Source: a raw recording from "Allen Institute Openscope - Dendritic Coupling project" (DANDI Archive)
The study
Awake, head-fixed mice free to run on a wheel watch Gabor-patch sequences or natural movies whose patterns are violated in later sessions. Two depths of a visual area are imaged together to ask whether coupling between apical dendrites and cell bodies depends on how well visual input matches predictions.

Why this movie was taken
It is one excerpt of many recordings, not chosen for its content, and may be uneventful. Female mouse 621603 (Rbp4-Cre;Camk2a-tTA;Ai93, 173 days), posteromedial visual area; two-photon GCaMP6f in layer 5 pyramidal neurons, brighter when calcium rises. Left panel: nominal 20 µm, aimed at apical dendrites; right: nominal 265 µm, aimed at cell bodies. A bright cell can ghost at the same spot in the other panel. Clip 0 to 44.41 s, 160 frames, each averaging three raw 10.7 Hz frames (about 0.28 s), so single 0.3 s images are barely resolved. Sequences (four 0.3 s Gabor images, 0.3 s blank) repeat every 1.5 s throughout; violating ones at 7.9-12.1, 24.4-27.1 and 40.9-44.4 s. Recorded mean running speed is 0 cm/s until about 40 s, then 1 and 22 cm/s in the last two 2.2 s bins. Motion-corrected and denoised by the authors; contrast fixed separately per panel; scale not recorded; orientation may be rotated or mirrored.

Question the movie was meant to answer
Does calcium signal in either plane change over time, where, and does any change relate to regular or violating sequences, to running, or to signal in the other plane?

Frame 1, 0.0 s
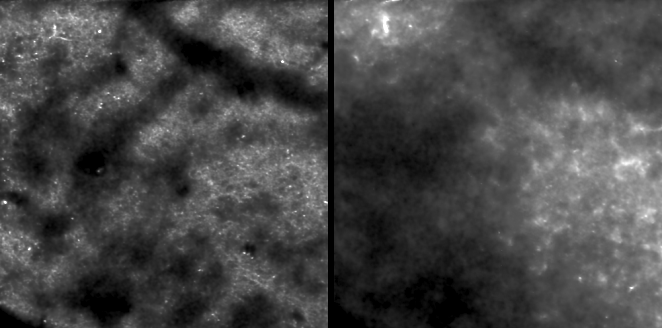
Layer 5 pyramidal neurons of the posteromedial visual area span the cortical depth. Their somata and basal dendrites gather mostly local and feedforward input, and a thick apical trunk rises to a tuft in layer 1, where feedback from other areas arrives. In other work, back-propagating action potentials and dendritic calcium spikes link the two ends. GCaMP6f brightens when calcium enters through these events, but it rises and decays too slowly to separate spikes within a 0.3 s image. The experiment asks whether tuft and deeper signals change together when a learned Gabor sequence is violated.

At the start, regular sequences are running and the mouse is still. The superficial plane is a dense mesh of fine puncta, as expected for tuft branches cut across, interrupted by unlabelled, branching blood vessels. The deeper plane is hazier: one patch holds bright clumps and a partial ring that could be a soma with a GCaMP-poor nucleus, but few cell bodies are clear, so many signals may be dendrites or neuropil. Its dim areas may partly reflect vessels overhead absorbing light. A bright branched process matches a fainter one at the same spot superficially, so it may be a ghost. One frame gives resting brightness, not activity.

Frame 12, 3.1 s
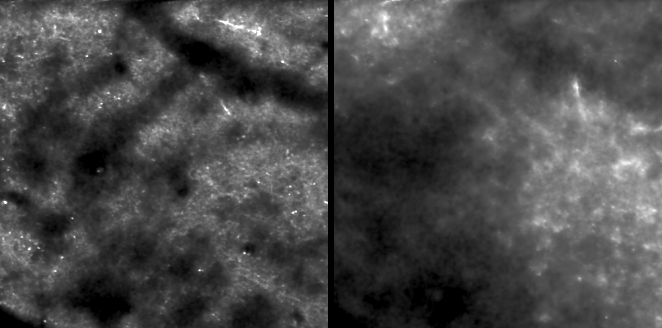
Individual layer 5 dendrites are producing brief, sparse calcium events while most of the population stays near its starting level. In the superficial plane, a thin process close to the branched one lights up by 0.6 s and fades by about 1.7 s. Around then, a tuft branch across the large vessel brightens, and by 3.1 s more of its length is lit.

Between 2.5 and 3.1 s, a short tuft segment on the near side of the vessel and a straight process in the deeper plane brighten together. They are offset and differ in orientation, so a same-spot ghost is unlikely. They could be a trunk and tuft branch of one neuron, coupled by back-propagating spikes or a dendritic calcium spike, but no connection is visible, and coincidence remains possible. The earlier tuft event has no clear deep partner.

The mouse is still and sequences are regular, so these events require neither violation nor running. The branched process dims in both planes, which fits the suspected ghost.

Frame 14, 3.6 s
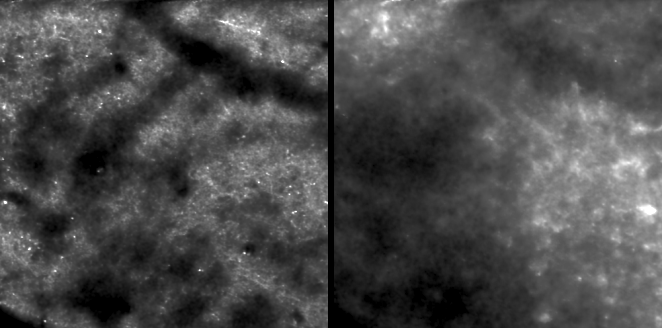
Calcium now falls together in the two dendrites that rose together, while a different layer 5 element in the deeper plane switches on. The deep straight process and the short tuft segment on the near side of the vessel both stay bright at 3.4 s; by 3.6 s the process has lost nearly all of its rise and the tuft segment more than half. Shared onset and offset strengthen the case that they belong to one neuron, or to two driven together, though one episode cannot decide. Neighbouring structures keep their appearance, so a focus shift is unlikely, and the fall probably reflects calcium clearance after spiking stopped. The tuft branch across the vessel also dims.

A further process, at the edge of the deep field near the branched one, peaks at 3.4 s and loses more than half its rise by 3.6 s. A compact deep spot flares between 3.4 and 3.6 s; such a fast rise suggests a spike burst or dendritic calcium spike, probably in a thick dendrite cut obliquely or part of a soma. The superficial plane shows no clear partner for it. Sequences are still regular and the mouse is still.

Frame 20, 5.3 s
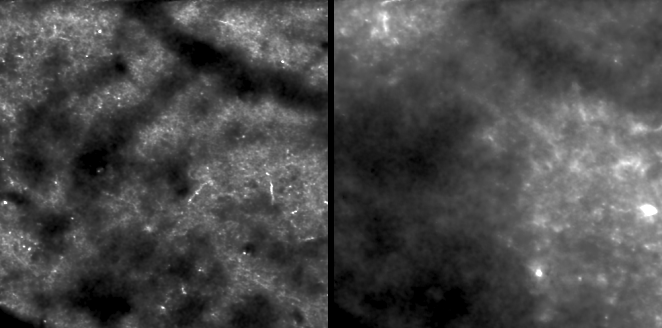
A second, wider episode of apparent trunk–tuft coupling begins near the end of this interval. Several separate tuft branches brighten weakly at 5.0 s and strongly by 5.3 s, and a small spot in the deeper plane follows the same course. That spot was already a faint point, so it is probably an apical trunk cut across rather than a soma. The active tuft segments spread laterally around its position, as branches of one layer 5 neuron would. A back-propagating burst or dendritic calcium spike could fill them together, but 0.28 s frames cannot show which end led.

Earlier, two short tuft processes beside the branched one flare at 3.9 s and fade by about 4.5 s, and a second deep spot, far from them at the field edge, peaks in the same sample. The deep element that flared at 3.6 s stays bright throughout, suggesting continued spiking or slow calcium clearance, although display saturation hides its time course.

Both planes also brighten faintly and diffusely together, most around 4.2–4.5 s; neuropil activity is possible, but so are light scatter, laser drift or slight brain movement. Sequences remain regular and the mouse still, so none of this needs violation or running.

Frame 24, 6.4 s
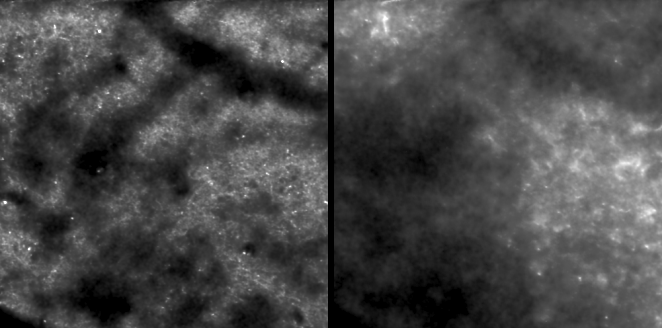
The layer 5 elements that were active are now clearing calcium, and no comparably wide event replaces them. The scattered tuft branches dim together by 5.6 s and sink into the mesh by 5.9 s. Their presumed trunk in the deeper plane is still near its peak at 5.6 s, halves by 5.9 s and shrinks to a faint point by 6.4 s. This shared decline supports one neuron spanning both planes. The tuft may fade first because thin branches, with more membrane per volume, extrude calcium faster, but display clipping of the deep spot could create the same lag. The trunk's halo fades with it, as out-of-focus light from a process running through the plane would.

The deep element active since 3.6 s also decays smoothly almost to its surroundings, so its sustained spiking has probably stopped. Two other deep elements fire briefly as it fades: a blurred one in the dimmer tissue beyond the bright patch peaks at 5.9 s, and a small spot near the decaying element peaks at 6.1 s. Neither has a clear tuft partner. Regular sequences continue and the mouse is still, so the decline needs no change in stimulus type or movement.

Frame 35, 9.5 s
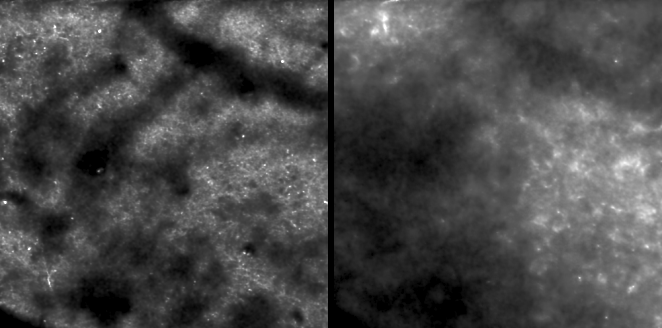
Individual layer 5 elements resume brief calcium events after a lull, each in a different place, while most of the population stays near its resting level. Little changes from 6.4 to 7.3 s. A deep point near the inner margin of the bright patch then rises, peaks at 8.1 s and has mostly cleared by 8.7 s. Its rise is already under way in the sample spanning the switch to violating sequences at 7.9 s, so the violation probably did not trigger it. A short deep process follows at 8.4 s and is weak again by 8.9 s.

At 8.9 s another faint deep point, probably a trunk cut across, flares as a short row of tuft segments lights up to one side of it. The tuft peaks at 8.9 s and the deep point at 9.2 s; both have faded by 9.5 s. This is a third candidate for trunk–tuft coupling, resting on two samples. At 9.5 s a forked tuft branch switches on along its length, and a small deep structure brightens far from it laterally, so a shared neuron is unlikely.

The mouse is still. Similar events occurred during regular sequences, so these could be mismatch responses or ongoing firing. A faint diffuse brightening of both planes by 9.5 s is smaller than the one near 4.2 s, so no distinct plane-wide response to violation is visible.

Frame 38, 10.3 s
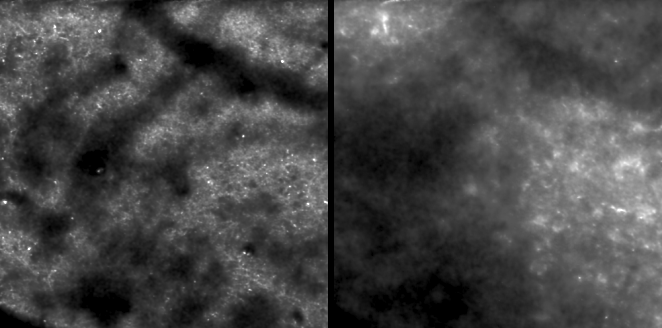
Layer 5 activity moves between individual elements again, and calcium clears from the pair that was active at 9.5 s. The forked tuft branch is still at full strength at 9.8 s, then falls abruptly by 10.1 s and has nearly merged with the mesh by 10.3 s. The small, laterally distant deep structure is already falling at 9.8 s and is close to background by 10.1 s, so the two follow different courses.

A thin, beaded process in the deeper plane brightens weakly at 9.8 s and strongly along its length by 10.1 s, staying bright at 10.3 s. A compact spot beyond its end flares at 9.8 s, peaks at 10.1 s and weakens by 10.3 s. Their overlapping but different time courses suggest two neurons, or separate compartments of one, each firing a short burst. A blurred patch in the dimmer tissue also brightens at 10.1 s and is little weaker at 10.3 s, perhaps a process just out of focus.

No clear tuft partner accompanies these deep events, so coupling is not evident here. Violating sequences continue and the mouse is still, but superficial activity is no denser than before them.

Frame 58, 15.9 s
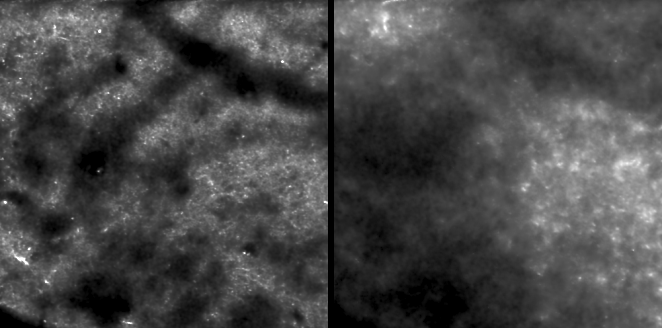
Strong single-element bursts in the deeper plane are followed by a group of tuft segments firing together in the superficial plane. The deep beaded process has mostly cleared by 10.6 s. A compact deep element near the inner edge of the bright patch then rises at 11.5 s, peaks at 11.7 s and is largely gone by 12.3 s: the strongest deep event of this interval, inside the violating run and without a clear tuft partner. Another element within the patch fires a similar burst at 14.8 s, during regular sequences, so neither type of sequence is needed.

In the superficial plane, a few tuft segments near the field edge flare together at 12.6–12.8 s. From 15.6 s a short, thick tuft stretch beyond the vessels lights up with smaller segments near it, and by 15.9 s they are strong. They were quiet at 15.1 s, so calcium rose in under a second. They are probably branches of one layer 5 tuft filled by a dendritic spike or back-propagating burst. The deeper plane shows no partner beneath them, but that tissue is dim and could hide a trunk.

A deep spot at the patch margin brightens at 12.3 s and again at 15.6–15.9 s. It lies far to the side of the active tuft and its first rise had no such partner, so the match is probably coincidence. The mouse is still.

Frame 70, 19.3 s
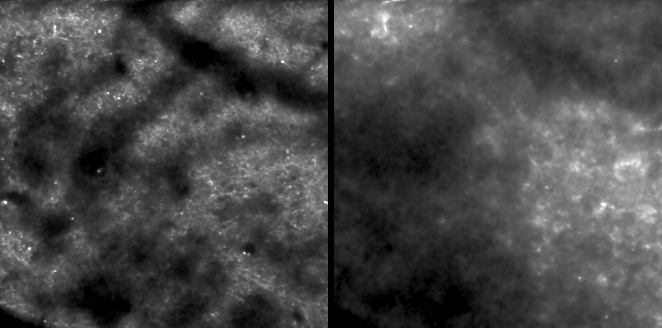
Layer 5 calcium passes from one isolated dendrite to another while the large tuft event ends unevenly. The smaller tuft segments that flared at 15.9 s have lost most of their signal by 16.2 s, whereas the thick stretch is then at its brightest, is weaker at 16.5 s, about a third of its peak by 17.0 s and near the mesh by 17.6 s. The thick stretch either kept spiking, held more calcium, or belongs to another neuron. The deep spot at the patch margin dims by 16.2–16.5 s, so its earlier rise gains no support as a coupled partner.

A straight tuft process is bright at 16.2–16.8 s, where the row of segments fired at 8.9 s; the deep point that flared then stays silent now, which weakens that pairing. Two further tuft spots brighten together at 17.0–17.3 s, and a blurred deep spot peaks at 17.0 s far from them. A smaller deep point peaks at 19.0 s, then a short, thick deep element flares at 19.3 s, probably a dendrite firing a burst. The partial ring and a nearby thin process look sharper by then, which could be a slight focus change rather than activity.

Sequences are regular and the mouse is still, so this sparse turnover probably reflects ongoing activity or ordinary visual drive.

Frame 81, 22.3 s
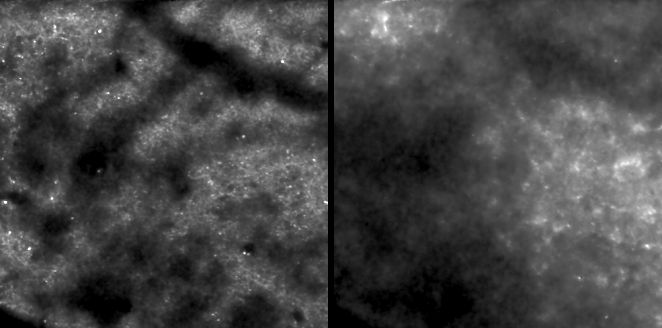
Layer 5 dendrites keep firing briefly one after another, and two of these events have possible partners in the other plane. The deep element that flared at 19.3 s has lost most of its calcium by 19.8 s, leaving a faint beaded process, so its burst was short. At 19.8 s a short tuft segment beside the vessel lights up while a blurred deep patch, already faintly visible, brightens at a nearby lateral position; both are much weaker by 20.4 s. At 21.2 s a different tuft spot and a deep process at the edge of the bright patch flare together, then fade by 21.8 s.

The members of each pair are offset, which argues against ghosts. Each could be a trunk and tuft of one neuron, but single coincidences at this sampling cannot exclude chance. A small deep point brightens alone at 22.3 s.

The partial ring barely changes, so it reports steady resting signal rather than a burst. Sequences remain regular and the mouse still, so paired events again need neither violation nor running.

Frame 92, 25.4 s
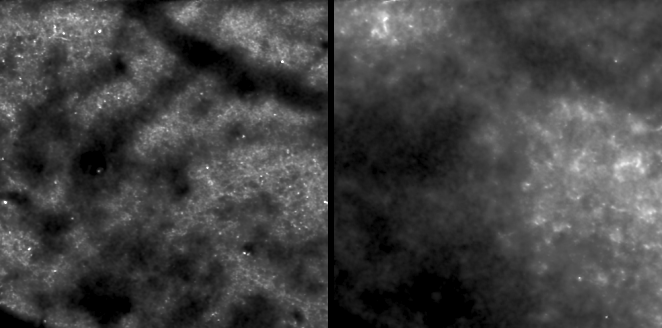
Layer 5 dendrites continue their brief, scattered firing across the switch to violating sequences at 24.4 s, without a plane-wide change in calcium. The deep point bright at 22.3 s has already dimmed by 22.9 s. At 23.2–23.5 s another compact deep element flares while a few tuft puncta light up to one side of it, and both have faded by 24.0 s. They are offset, so a ghost is unlikely; this is another possible trunk–tuft pair, seen in one short episode.

A further deep spot is barely above its surroundings at 24.0 s, rises steeply at 24.3 s, peaks at 24.6 s and is nearly gone by 25.4 s, probably a trunk cut across during a short burst. It is already strong in the sample that spans the switch, so the violation is an unlikely trigger, though a 0.28 s frame cannot order the two exactly. A process at the top of the bright patch brightens at 24.9 s and peaks at 25.1 s, with a small deep spot alongside; both come after the switch, but similar events also occurred during regular sequences. The mouse remains still, and the partial ring is steady.

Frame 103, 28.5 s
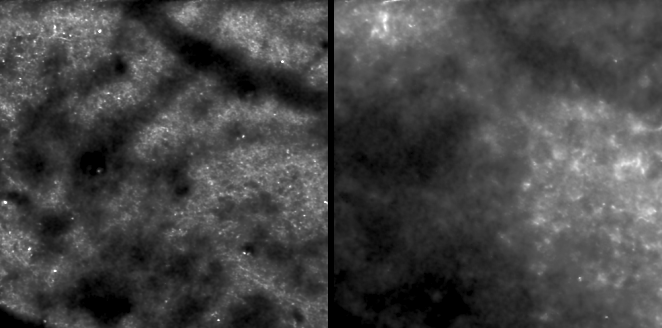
One side of the deep partial ring now fires a short calcium burst, which changes how that structure should be read. It looks ordinary at 26.8 s, brightens at 27.1 s, peaks at 27.4 s along one arm only, and has lost most of the extra signal by 27.7–27.9 s. A spiking soma would normally brighten around its whole rim, so the active arm is more likely a dendrite running past or through the ring. No clear tuft partner flares with it. Soon afterwards a compact spot at the inner margin of the bright patch fires alone, peaking at 28.2 s and more than halved by 28.5 s, probably another dendrite cut across.

Before that, a loose group of tuft puncta brightens at 25.7–26.0 s and fades by 26.5 s, probably branches of one tuft, without an obvious deep partner. At 28.5 s a thin deep process and a rounded body near the vessel shadow look clearer, which could be weak activity or a slight focus change.

The arm's rise straddles the return to regular sequences at 27.1 s, so its trigger is unresolved. The mouse is still, and neither plane responds as a whole.

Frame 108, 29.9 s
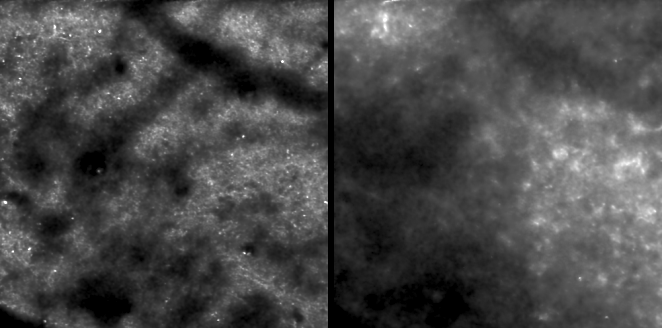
A rounded layer 5 structure near the inner edge of the deep bright patch becomes active, the best candidate for a firing cell body so far. It was already faintly visible at 28.5 s and changes little to 29.3 s, then brightens at 29.6 s and is brightest at 29.9 s. Its signal rises across a compact, roughly round outline rather than along one arm, as it did on the partial ring, so a small soma is plausible. A thick dendrite cut across, or a bouton-rich clump, could look similar. The stepwise rise probably reflects several spikes whose calcium adds up faster than it is cleared.

No tuft segment clearly brightens with it, so this event gives no evidence of coupling, although its tuft could lie outside the field. The partial ring stays steady, and the rounded body near the vessel shadow is little changed, so it shows no clear burst. Sequences are regular and the mouse is still; neither violation nor running is needed.

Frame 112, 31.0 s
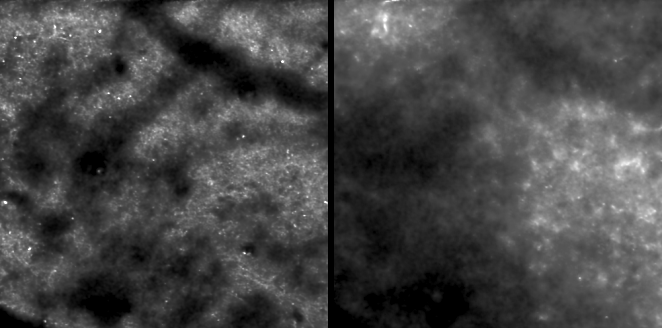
The rounded layer 5 structure now clears its calcium, ending the burst that made it the best soma candidate. Its signal falls steeply from 29.9 to 30.2 s and is close to its earlier level by 30.4 s, leaving only a faint round outline to 31.0 s. The whole profile fades together, as expected if one compartment filled and emptied, which modestly supports a soma over a passing dendrite. This fast decline fits GCaMP6f after a few spikes. Nearby clumps and the partial ring stay steady, so focus drift is an unlikely cause.

A short oblique arm of a deep process beside the vessel shadow also loses its signal over the interval, perhaps from a separate brief event.

In the superficial plane, a small row of tuft puncta between the vessels becomes clearer from 30.4 s and stays visible at 31.0 s, probably weak activity in one branch, with no evident deep partner. Sequences are regular and the mouse still, so this turnover again needs neither violation nor running.

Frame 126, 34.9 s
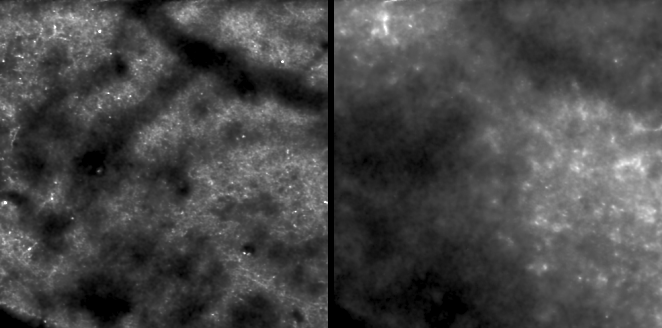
A further candidate for trunk–tuft coupling appears early in this interval, alongside an equally strong deep burst that has no partner. A compact deep element at the inner margin of the bright patch rises at 31.3 s and peaks at 31.6 s, probably a thick dendrite or trunk filled by a burst. Short tuft segments rise and peak with it, the strongest lying slightly to one side of its lateral position. They differ in place and shape, so a ghost is unlikely. The tuft has cleared by 31.8 s and the deep element by about 32.1 s, which fits one neuron, but one episode cannot exclude chance.

A separate deep point in dim tissue, far from the patch, starts at 31.6 s, peaks at 32.1 s and decays through 33.0 s, without an evident tuft partner. At 32.7 s a thin straight tuft process and a blurred deep spot peak together for one sample, another possible but distant pair.

Little else changes until 34.6 s, when a row of tuft puncta between dark vessel areas brightens and a deep clump weakly rises. These lie far apart laterally, so a shared neuron is unlikely. Sequences are regular and the mouse is still, so even the strong paired event needs neither violation nor running.

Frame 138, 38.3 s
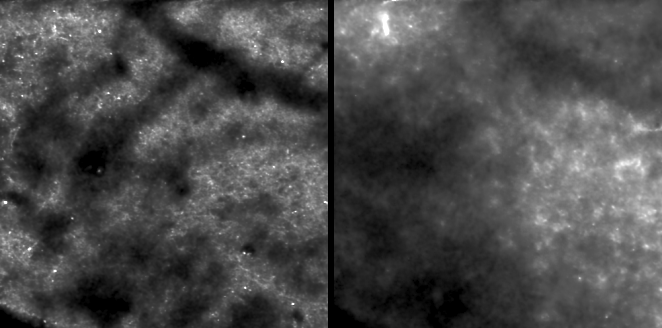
A set of layer 5 tuft branches near the tissue edge fires together twice, the clearest sign in this stretch of one tuft acting as a unit. At 35.2–35.5 s several separate branches there brighten within a sample or two and fade by 36.0 s. At 37.1–37.4 s a similar set lights up again, and at least two of the same branches take part. Repeated joint firing favours branches of one neuron, filled by a dendritic calcium spike or back-propagating burst, over chance. The deep tissue beneath is dim and shows no partner. In between, two short tuft segments nearer the branched process are active only at 36.0–36.3 s.

The tuft row and deep clump that rose at 34.6–34.9 s part ways: the clump is nearly gone by 35.5 s, while the row stays bright until then and merges with the mesh by about 36.0 s, so they still look unrelated.

At 38.3 s the deep branched process brightens sharply within one sample and looks thicker. Its superficial match rises slightly in the same sample, which supports a ghost. Neighbouring deep points keep their sharpness, so a calcium rise is more likely than a focus shift. Sequences are regular and the mouse is still.

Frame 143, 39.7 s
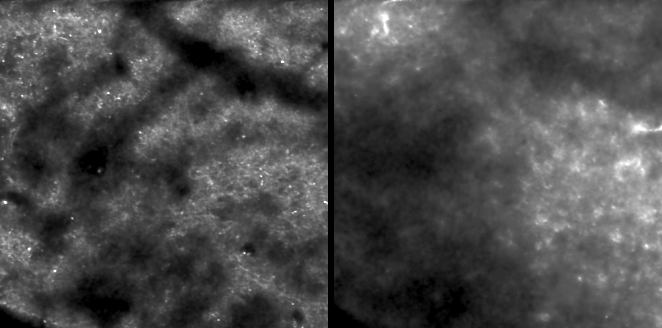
A layer 5 process next to the vessel shadow in the deeper plane fires a strong calcium burst at the end of this interval. It creeps up until 39.4 s, then by 39.7 s both its thickened end and the thin stretch leaving the field brighten sharply. Filling both parts within one sample suggests spikes or a dendritic spike in a connected thick dendrite, or possibly a small soma with its process. The partial ring and nearby clumps stay equally sharp, so this is calcium rather than a focus shift.

A separate compact element at the upper margin of the bright patch switches on in the same sample; shared input or chance could explain that. No tuft segment clearly brightens with either, so coupling is not evident.

The deep branched process is itself ending a burst: it is brightest at 38.5 s, falls to about half by 39.1 s and is close to its earlier look by 39.7 s. This fast rise and smooth decay fit a calcium transient rather than a change of focus. Both planes also brighten faintly as a whole towards 39.7 s. Sequences are still regular, and the burst comes before recorded running and the next violation.

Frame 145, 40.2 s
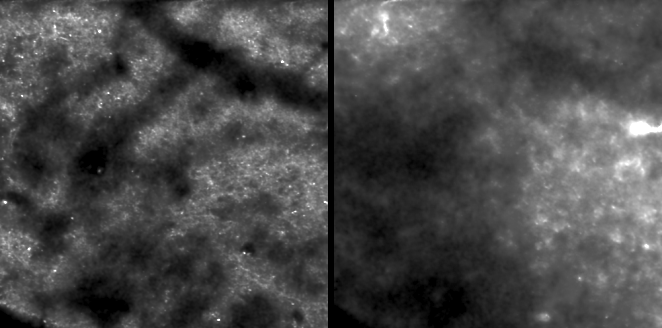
The layer 5 process beside the vessel shadow keeps accumulating calcium, making this the strongest deep event so far. Its thickened end grows much brighter from 39.7 to 39.9 s and stays intense at 40.2 s, as the thin stretch leaving the field fills in further. A rise over successive samples suggests repeated spikes or a sustained dendritic calcium spike, rather than one brief spike. The rounded end joined to a process now looks more like a small soma with a dendrite, but a thick dendrite remains possible, and display clipping exaggerates its width.

By 40.2 s a weak copy, a rounded spot with the same thin stretch, appears at the same place in the superficial plane. The matching position, shape and timing mark it as a ghost of the deep source, not a tuft response. No other tuft segment clearly follows the strong burst.

The element at the upper margin of the bright patch instead fades by 40.2 s, so the shared onset was probably chance or brief common input. Two small, distant deep spots brighten at 40.2 s. The burst began before the violation at 40.9 s. Coarse running bins leave a link to movement onset unresolved.

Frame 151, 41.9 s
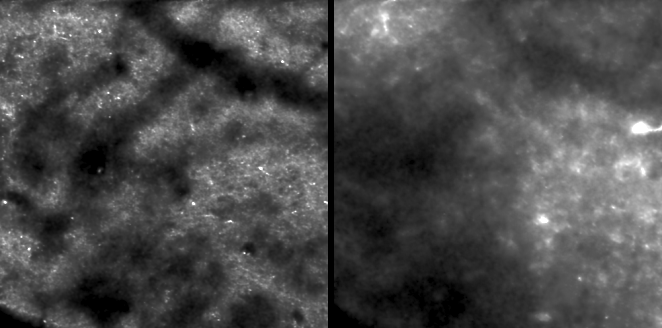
A new candidate for trunk–tuft coupling appears at 41.9 s, when a compact deep element near the inner margin of the bright patch flares from a faint clump. Several short tuft segments, weakly up at 41.6 s, peak with it, spread around its lateral position, as branches of one layer 5 neuron would. Their different shapes and offsets argue against a ghost. It comes about 1 s after violating sequences begin, close to when the changed fourth image would appear if the design matches a related study (PMC10192216), in a bin with slight running; but similar pairs occurred without either.

The process beside the vessel shadow peaks at 40.2–40.5 s. Its core is clipped, but its unclipped margin falls to about half by 41.3–41.6 s and then more slowly to 41.9 s, which fits calcium clearance with some continued spiking. Its faint superficial ghost declines too.

The arm of the partial ring that fired at 27.4 s fires again at 40.8 s, and a lower part of the same side brightens at 41.9 s, which further supports separate passing dendrites over one soma. The deep point in dim tissue that fired at 32.1 s is active again at 40.5–41.1 s. Both planes carry a slight diffuse brightening present before the violation, with no step at its onset.

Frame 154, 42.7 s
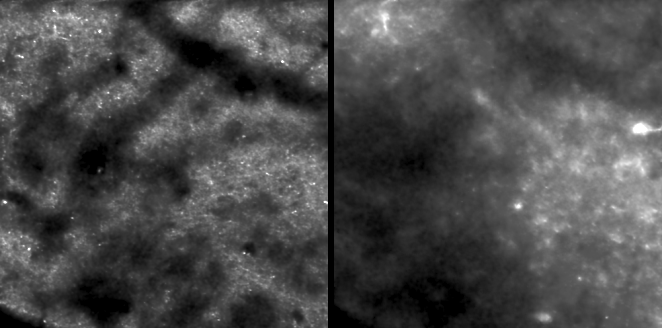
The pair that flared at 41.9 s now clears calcium in both planes, and other layer 5 dendrites take over. The compact deep element is still bright at 42.2 s, weak by 42.5 s and close to a faint clump by 42.7 s. Its possible tuft branches have largely sunk into the mesh over the same interval, which modestly supports one neuron spanning both planes.

A small deep spot near that element rises at 41.9 s and peaks at 42.2 s. The ring's lower corner peaks then too and fades by 42.5 s while the other arm stays steady, again suggesting a separate dendrite. At 42.5 s a new deep point at the patch's inner margin switches on and persists, probably a trunk cut across, and a blurred oblique process beyond the patch, slowly rising before this, brightens clearly by 42.7 s. Neither has a clear tuft partner.

The core of the process beside the vessel shadow remains clipped, but its thin stretch has lost about two thirds of its 41.9 s signal by 42.7 s, so calcium is clearing. The last samples fall in the faster running bin during violating sequences, yet the slight diffuse brightening of both planes eases rather than grows.

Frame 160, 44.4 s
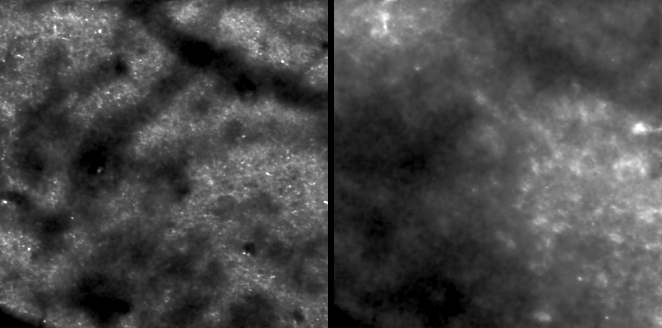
Layer 5 dendrites mostly clear calcium as the clip ends, each at its own pace. The deep point at the patch's inner margin weakens by 43.0 s and is almost gone by 43.3 s, a short burst probably in a trunk cut across. The oblique process beyond the patch lasts longer: one compact part stays bright from 43.0 to 43.9 s, then falls close to its surroundings by 44.4 s, suggesting repeated spikes.

The process beside the vessel shadow clears from its thin stretch slightly ahead of its thick end, whose core still looks bright at 44.4 s. That brightness is partly display clipping: the unclipped margin of the thick end is by then below a tenth of its peak. A drawn-out decline over four seconds fits a large calcium load with spiking that continued for a time. The faint superficial ghost of this source fades in step and is gone by about 44 s, so crosstalk from deep to superficial is weak but real.

No clear tuft event accompanies these changes. Faster running and violating sequences coincide here, yet neither plane brightens further as a whole, and one such episode cannot separate their effects.

